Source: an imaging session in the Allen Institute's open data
# Running and rest favour different cells in the middle depths of mouse visual cortex

Eighty micrometres is only a few cell bodies deep. In the primary visual cortex of this mouse, it was enough to change what running did to the circuit. Excitatory neurons 242 µm below the surface were, on average, about as active when the animal ran as when it sat still. At 322 µm they were 1.8 times as active, and three times as many of them were reliably excited by running.

The mouse also did something that no protocol asked for. Between runs its eyelids narrowed, and for minutes at a time it sat motionless while the eye tracker lost its pupil. The cortex grew busier in these spells, and a recurring set of cells became especially active. Through all of this the population kept reporting what was on the screen. Behavioural state changed which cells were active and how much, but it changed the visual message very little.

## The circuit and the experiment

Signals from the eye pass through the thalamus and arrive mainly in layer 4 of the primary visual cortex. Layer 4 drives layer 2/3 above it, which sends its output to other cortical areas. Local inhibitory cells and the brain's arousal systems regulate both stages. Other imaging work puts the border between these layers near 300 µm (O'Herron et al., 2020, eNeuro). The six planes recorded here, spaced 16 µm apart from 242 to 322 µm, therefore probably run from lower layer 2/3 into the top of layer 4. Below, "upper cells" are those in the top two planes and "lower cells" those in the bottom two.

The animal was a six-month-old female from the Allen Institute's V1 Deep Dive project. Her excitatory neurons made the calcium indicator GCaMP6s, and each plane was imaged six times a second for an hour. Many neurons showed up in more than one plane, so 3,014 cell outlines came down to about 1,812 distinct cells. Activity is given mostly as the rate of large calcium transients, which probably mark bursts of spikes. The average cell produced 1.1 a minute.

The mouse was head-fixed, free to run, and had no task. In separate blocks she saw drifting gratings, either filling the screen or confined to a 30° patch. She also saw spots and photographs flashed about three times a second, a repeated 30-second film, and five minutes of plain grey. Signals in the tissue began to rise 50 to 100 ms after a small grating appeared.

She ran for 20% of the session, at a median of 18 cm/s. For 23% she sat with her eye open and well tracked. For 22% she was still and her pupil could mostly not be found, a state called "deep rest" here. The remainder lay between these states. "Still" on its own covers all her motionless time, about a third of which was deep rest.

## The lower the cell, the more running excites it

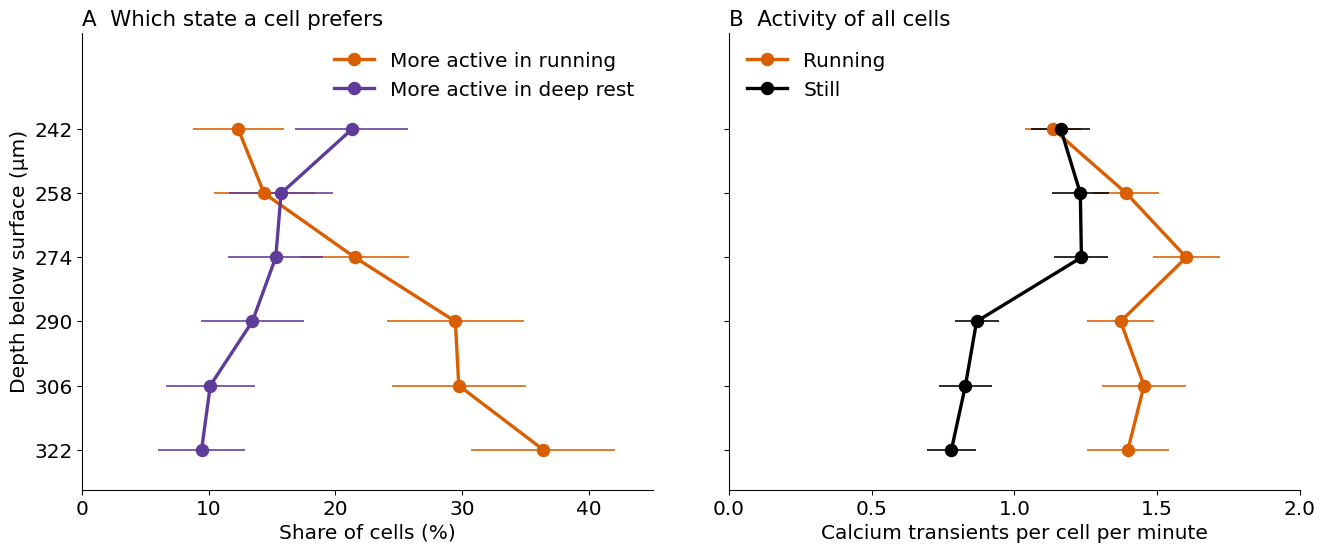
Running reliably excited 23% of the cells and quieted 9%, where chance would give under 1% of each. The excited share climbed with every plane, from 12% at 242 µm to 36% at 322 µm (panel A; bars are 95% intervals). The ratio of running to still activity climbed with it: 1.0, 1.1, 1.3, 1.6, 1.8 and 1.8 from top to bottom. Each cell's relation to running was a lasting trait, correlating at 0.69 between the two halves of the session.

The top plane's apparent indifference owes something to deep rest, when its cells were especially busy. Against open-eyed stillness alone, running raised activity in every plane, from 1.2-fold at the top to 2.1-fold at the bottom, and reliably quieted only about 3% of cells. Large transients also respond more steeply than activity as a whole: with small calcium events included, the ratio of running to still activity ran from 1.0 to 1.5.

Panel B shows how the gradient arises. In the still mouse, the three lower planes were quieter than the three upper ones, at about 0.8 transients a minute against 1.2. Running brought the lower planes up to about 1.4 and erased their deficit. The lower cells seem to need an aroused animal to be as active as their neighbours above, although transients may also be harder to detect at depth.

A brain that shifts during running could fake a depth effect. But a neuron seen in two adjacent planes showed a similar running effect in both (correlation about 0.7 over 1,064 pairs), whereas a shift of focus would brighten it in one and dim it in the other. The gradient appeared in all four quarters of the field, among cells with weak and with strong signals, and in 24 of 30 separate runs. It also survived heavier removal of the glow from surrounding axons and dendrites.

Earlier work would not have predicted this. Pakan et al. (2016, eLife) found no significant difference in running effects between layers 2/3 and 4. Within layer 2/3, Dipoppa et al. (2018, Neuron) found no depth trend in how running changed the visual responses of pyramidal cells. They did find that VIP interneurons, which can release excitatory cells from inhibition, follow running more closely with depth. That is one candidate mechanism. Another is that running strengthens thalamic input, and the lower cells receive more of it. Both are guesses, since neither inhibitory cells nor the thalamus were recorded.

## Running amplifies flashes and quiets the response to nothing

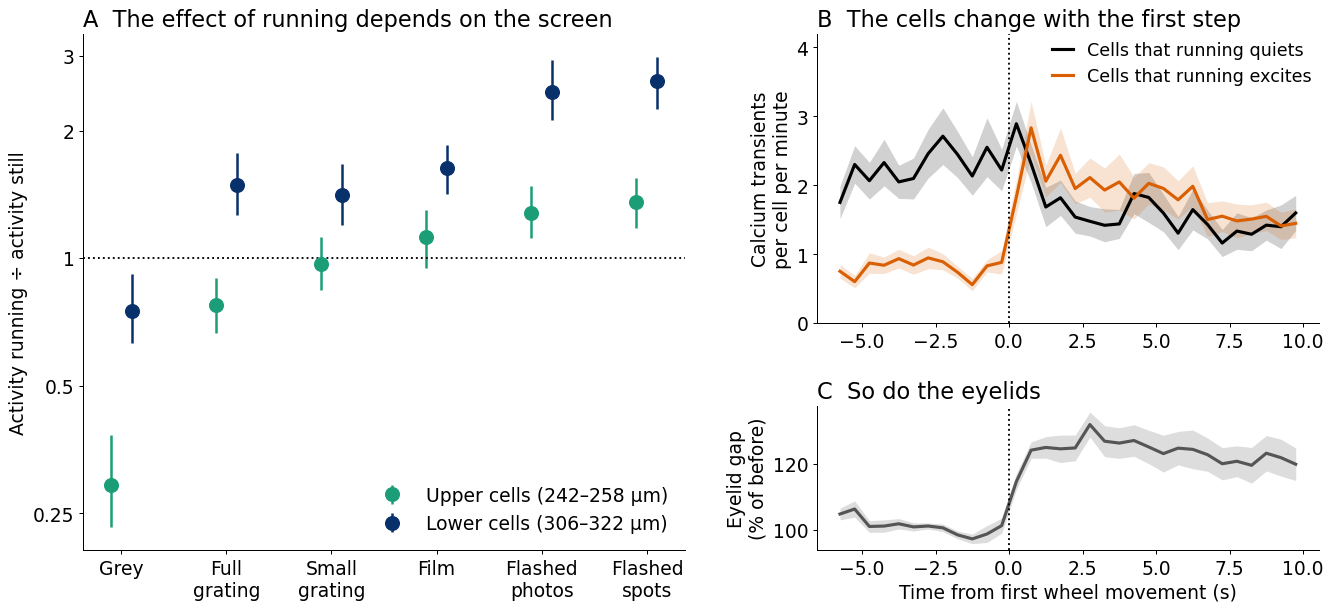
Running had no single gain. In the one block of grey screen it roughly halved population activity, to 0.53 of the still level, or 0.7 of the level in open-eyed stillness alone. It multiplied activity by 1.1 during full-screen gratings, 1.2 during small gratings and 1.3 during the film. During flashed photographs and spots the factors were 1.7 and 1.8.

Depth and stimulus combined (panel A, with 95% intervals). Upper cells facing grey fell to about 0.3 of their still activity, while lower cells facing flashes rose about 2.6-fold. The lower cells were favoured under every stimulus.

One run happened to span two changes of stimulus. During the last photographs the cells produced 2.7 transients a minute. When the screen went grey they dropped to 0.3, although the mouse sped up from 16 to 27 cm/s. When small gratings began they returned to 1.6. Movement alone was not driving the population.

The boost also wore off. During the film, running multiplied activity by 1.8 when the mouse had barely run in the previous minute, and by about 1.25 when she had run for more than half of it. During full-screen gratings the factor fell from 1.6 to 0.9, and by the end of one long run during photographs the boost had gone too. The flashed stimuli happened to catch more fresh starts, which inflates their advantage. With recent running matched at 15 to 30 seconds, however, the order held: about 0.5 for grey, 1.1 to 1.2 for gratings and film, and 1.4 to 1.7 for flashes.

In the thalamus, running is known to favour rapidly changing stimuli and cells with brief responses to light onset (Aydın et al., 2018, Nature Communications). Such an input could explain both the preference for flashes and the stronger effect near layer 4. If running also raises cortical inhibition, it would quiet the cells when there is nothing to see. The fading suggests that the start of a run, when the animal rouses and her eyes widen, matters more than the leg movements.

## The cells change with the first step

These neurons gave little warning that the mouse was about to run (panel B above; shading is the standard error). Across 34 starts that followed a pause of at least ten seconds, the cells that running excites showed no rise beforehand. In the first second after the wheel moved, their rate nearly tripled, from 0.8 to 2.3 transients a minute. It then sagged to 1.5 by ten seconds. Their fluorescence went on building for about five seconds, because the slow indicator sums successive bursts. The cells that running quiets fell after one to two seconds.

The population's pattern in the two seconds after a start could be told from earlier stillness in about 80% of cases, where chance is 50%. For the two seconds before a start the figure was 56 to 73%, depending on how activity was measured, so there may be a faint prelude.

The eyes changed just as abruptly. The gap between the lids widened by a quarter within the first second (panel C), and the pupil dilated and shifted. Starts with a wider opening brought a larger response (correlation 0.5 over the 26 with the eye tracked), so part of the opening burst may be a response to a changed image on the retina. The lids are not the whole story, because at a matched lid gap running still raised activity, and more so in the lower cells. The timing fits a circuit that is mainly informed of a change of state, whether through the eye, the thalamus or a neuromodulator such as acetylcholine.

## A recurring set of cells becomes active in deep rest

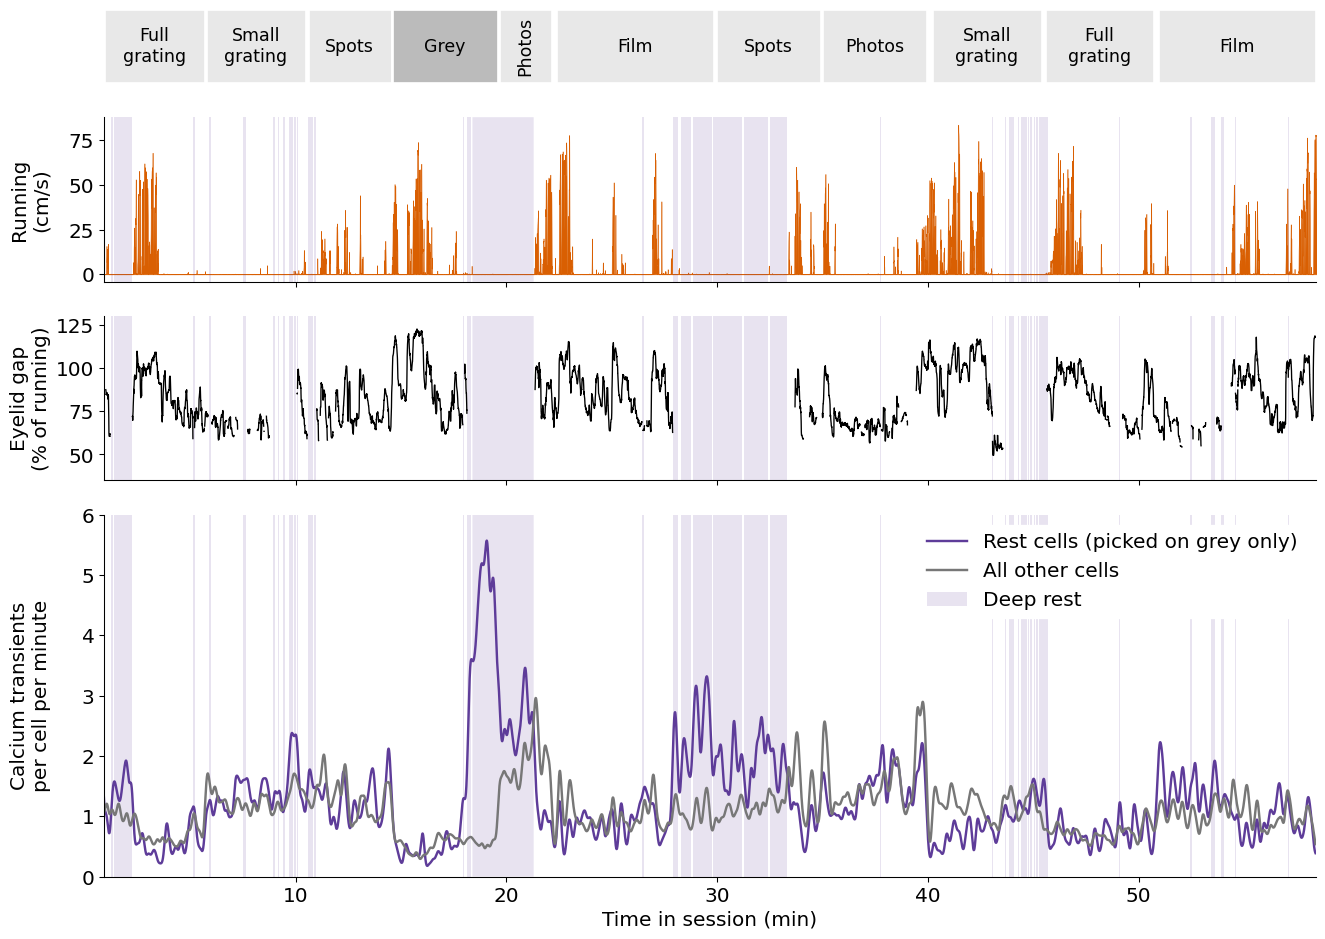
After each run the eyelids slowly narrowed, reaching about two-thirds of their running gap within one to two minutes. The tracker failed more often as they did. It lost the pupil in 5% of frames during running and in 69% once the mouse had been still for over two minutes. In deep rest, shaded in the figure, the lids themselves could almost never be measured. The two longest spells lasted about three and five minutes.

Under the same stimuli, the cells produced 1.19 transients a minute in deep rest against 0.82 in open-eyed stillness. Activity was higher in all eight stimulus blocks that allowed the comparison. In all, 14% of cells were reliably more active in deep rest and only 0.6% less active, the latter being the chance level. With a stimulus on the screen, the circuit was usually quietest when the mouse was open-eyed but motionless, presumably the middle of her arousal range.

The same cells came back each time. The purple trace follows the tenth of the population that rose most in deep rest on the grey screen. Their large peak there is inflated by that choice, but the rest of the trace is an independent test. Under other stimuli, deep rest raised their activity 2.3-fold, against 1.3-fold for all other cells. They did this both before and after the grey period, and they fell back within ten seconds when a run ended a long spell, so slow drift in the recording cannot explain them.

Most rest cells were not running cells, but the two traits were not opposites. Measured against open-eyed stillness, running excited 15% of the cells that reliably preferred deep rest, compared with 24% of all cells. Rest cells were commoner at the top of the volume than at the bottom, 21% against 9%, but slow chance fluctuations could have produced that trend (p = 0.07).

One possible explanation is drowsiness, in which cortical cells tend to fire in shared bursts that calcium imaging detects well. Consistent with this, population fluctuations on the grey screen were about a third larger in deep rest than in open-eyed stillness. Head-fixed mice are known to fall asleep often during imaging (Turner et al., 2020, eLife). But no brain waves were recorded here, and the pupil, when it could be measured, did not keep shrinking as rest lengthened. Rest cells may instead respond to the change in view caused by a lowered lid, although they were no more likely than other cells to prefer dark spots.

## The visual message survives both rest and time

A lost pupil did not mean a blind mouse. From one second of population activity, the matching second of the film could be identified 84% of the time during running and 83% in open-eyed stillness. In deep rest it was still 77%, judged against patterns taken only from the other states. Chance is 3%. Twelve photographs, always shown in the same order, were told apart 79% of the time in deep rest and 85% during running. Running therefore added much activity but little accuracy on these fairly easy discriminations.

Individual cells kept their preferences too. Between grating blocks 35 to 45 minutes apart, preferred orientation moved by a median of 11° for small gratings and 14° for full-screen ones. Dividing the same trials without regard to time gave the same 11° and 14°, so the apparent movement was trial-to-trial noise.

The film reliably drove 59% of cells. Their response profiles correlated at 0.44 within a block and 0.41 between blocks half an hour apart. Back-to-back showings were slightly more alike than showings a few minutes apart, but the difference grew no further.

The simplest reading is that a cell's wiring fixes what it prefers, while state sets how readily it fires. With so many cells reporting, their combined pattern stays recognisable when the balance among them shifts.

## A small grating outdoes one that fills the screen

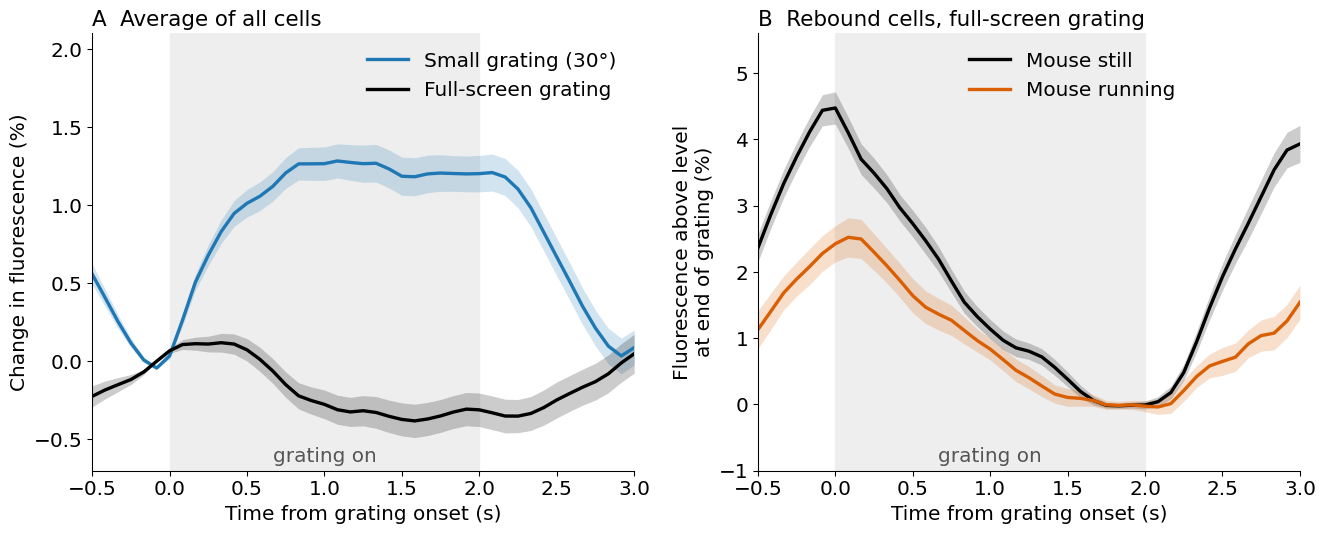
A quarter of the cells had a receptive field that the spots could map, and about four in five of those fields were centred inside the 30° patch. The patch was much the better stimulus (panel A, where the full-screen trace dips because it starts from the rebound described below). It evoked tuned responses in 43% of cells, against 26% for the full screen. Among the 933 cells tuned to either, the best grating raised fluorescence by an average of 27% when small and 12% when large. The small grating was more than twice as effective in 61% of these cells, and the large one in 15%.

In the open-eyed, still mouse, a high-contrast grating covering the whole screen left total activity where a blank screen did, at 0.58 transients a minute against 0.57. The small grating raised it to 1.38. Yet the full-screen grating was well represented: across the session, its direction and stripe width could be identified among 24 alternatives on 91% of single trials. It changed which cells were active while adding little to the total.

This is surround suppression, a standard property of visual cortex, to which somatostatin interneurons that pool activity over a wide area are known to contribute (Adesnik et al., 2012, Nature). As that account predicts, cells with fields near the centre of the patch preferred it most, by 3.4-fold against 1.5-fold for cells near or beyond its edge. Running is known to weaken the suppression (Ayaz et al., 2013, Current Biology), and here it cut the small grating's advantage in total activity from 2.4-fold to 1.7-fold. The advantage was also only 1.8-fold in the still mouse with narrowed lids, however, so the relief was not specific to running.

One result ran against expectation. The share of cells tuned to the small grating fell from about half in the upper planes to a third in the lower ones, whereas O'Herron and colleagues, working in anaesthetised mice, found responsiveness rising with depth. Poorer optics at depth could contribute, and so could a mouse that spent most of the hour sitting still.

## Some cells fire when the large grating ends

About 9% of cells became active when a full-screen grating disappeared, against 0.2% expected by chance (panel B above). Their fluorescence began to rise about a quarter of a second after the screen turned grey and kept rising until the next grating cut it off.

In the still mouse these cells produced 0.5 transients a minute during the grating and 2.3 in the second after it. Their rate on a long grey screen was about 1.3. The grating thus held them below their usual level, and they overshot on release. On the eight trials when the next grating was withheld, they stayed high, at about 2.0, for two more seconds. The small grating did not hold them down on average.

The rebound belonged mainly to the upper cells, occurring in 13% of them and 4% of lower ones. Running roughly halved the rate after the grating, but it did the same to these cells on a long grey screen, so they still overshot their usual level. Rebound cells were no more likely than others to be rest cells. Release from the inhibition that produces surround suppression is the probable cause, although an input that signals the end of a stimulus could do the same.

## What this adds up to

In this one mouse, a thin slab of cortex held a steady visual code carried by a shifting mix of cells. The upper cells were comparatively active in stillness, more often rebounded after large stimuli, and were strongly quieted by running when there was nothing to see. The lower cells were less active in stillness and gained most from running, above all when the screen was flashing. Whether this marks a true boundary between layers, and whether it holds in other animals, needs more than one session. It does show that a recording at 240 µm and one at 320 µm, made in the same animal at the same moment, can give very different answers to how much running excites visual cortex.

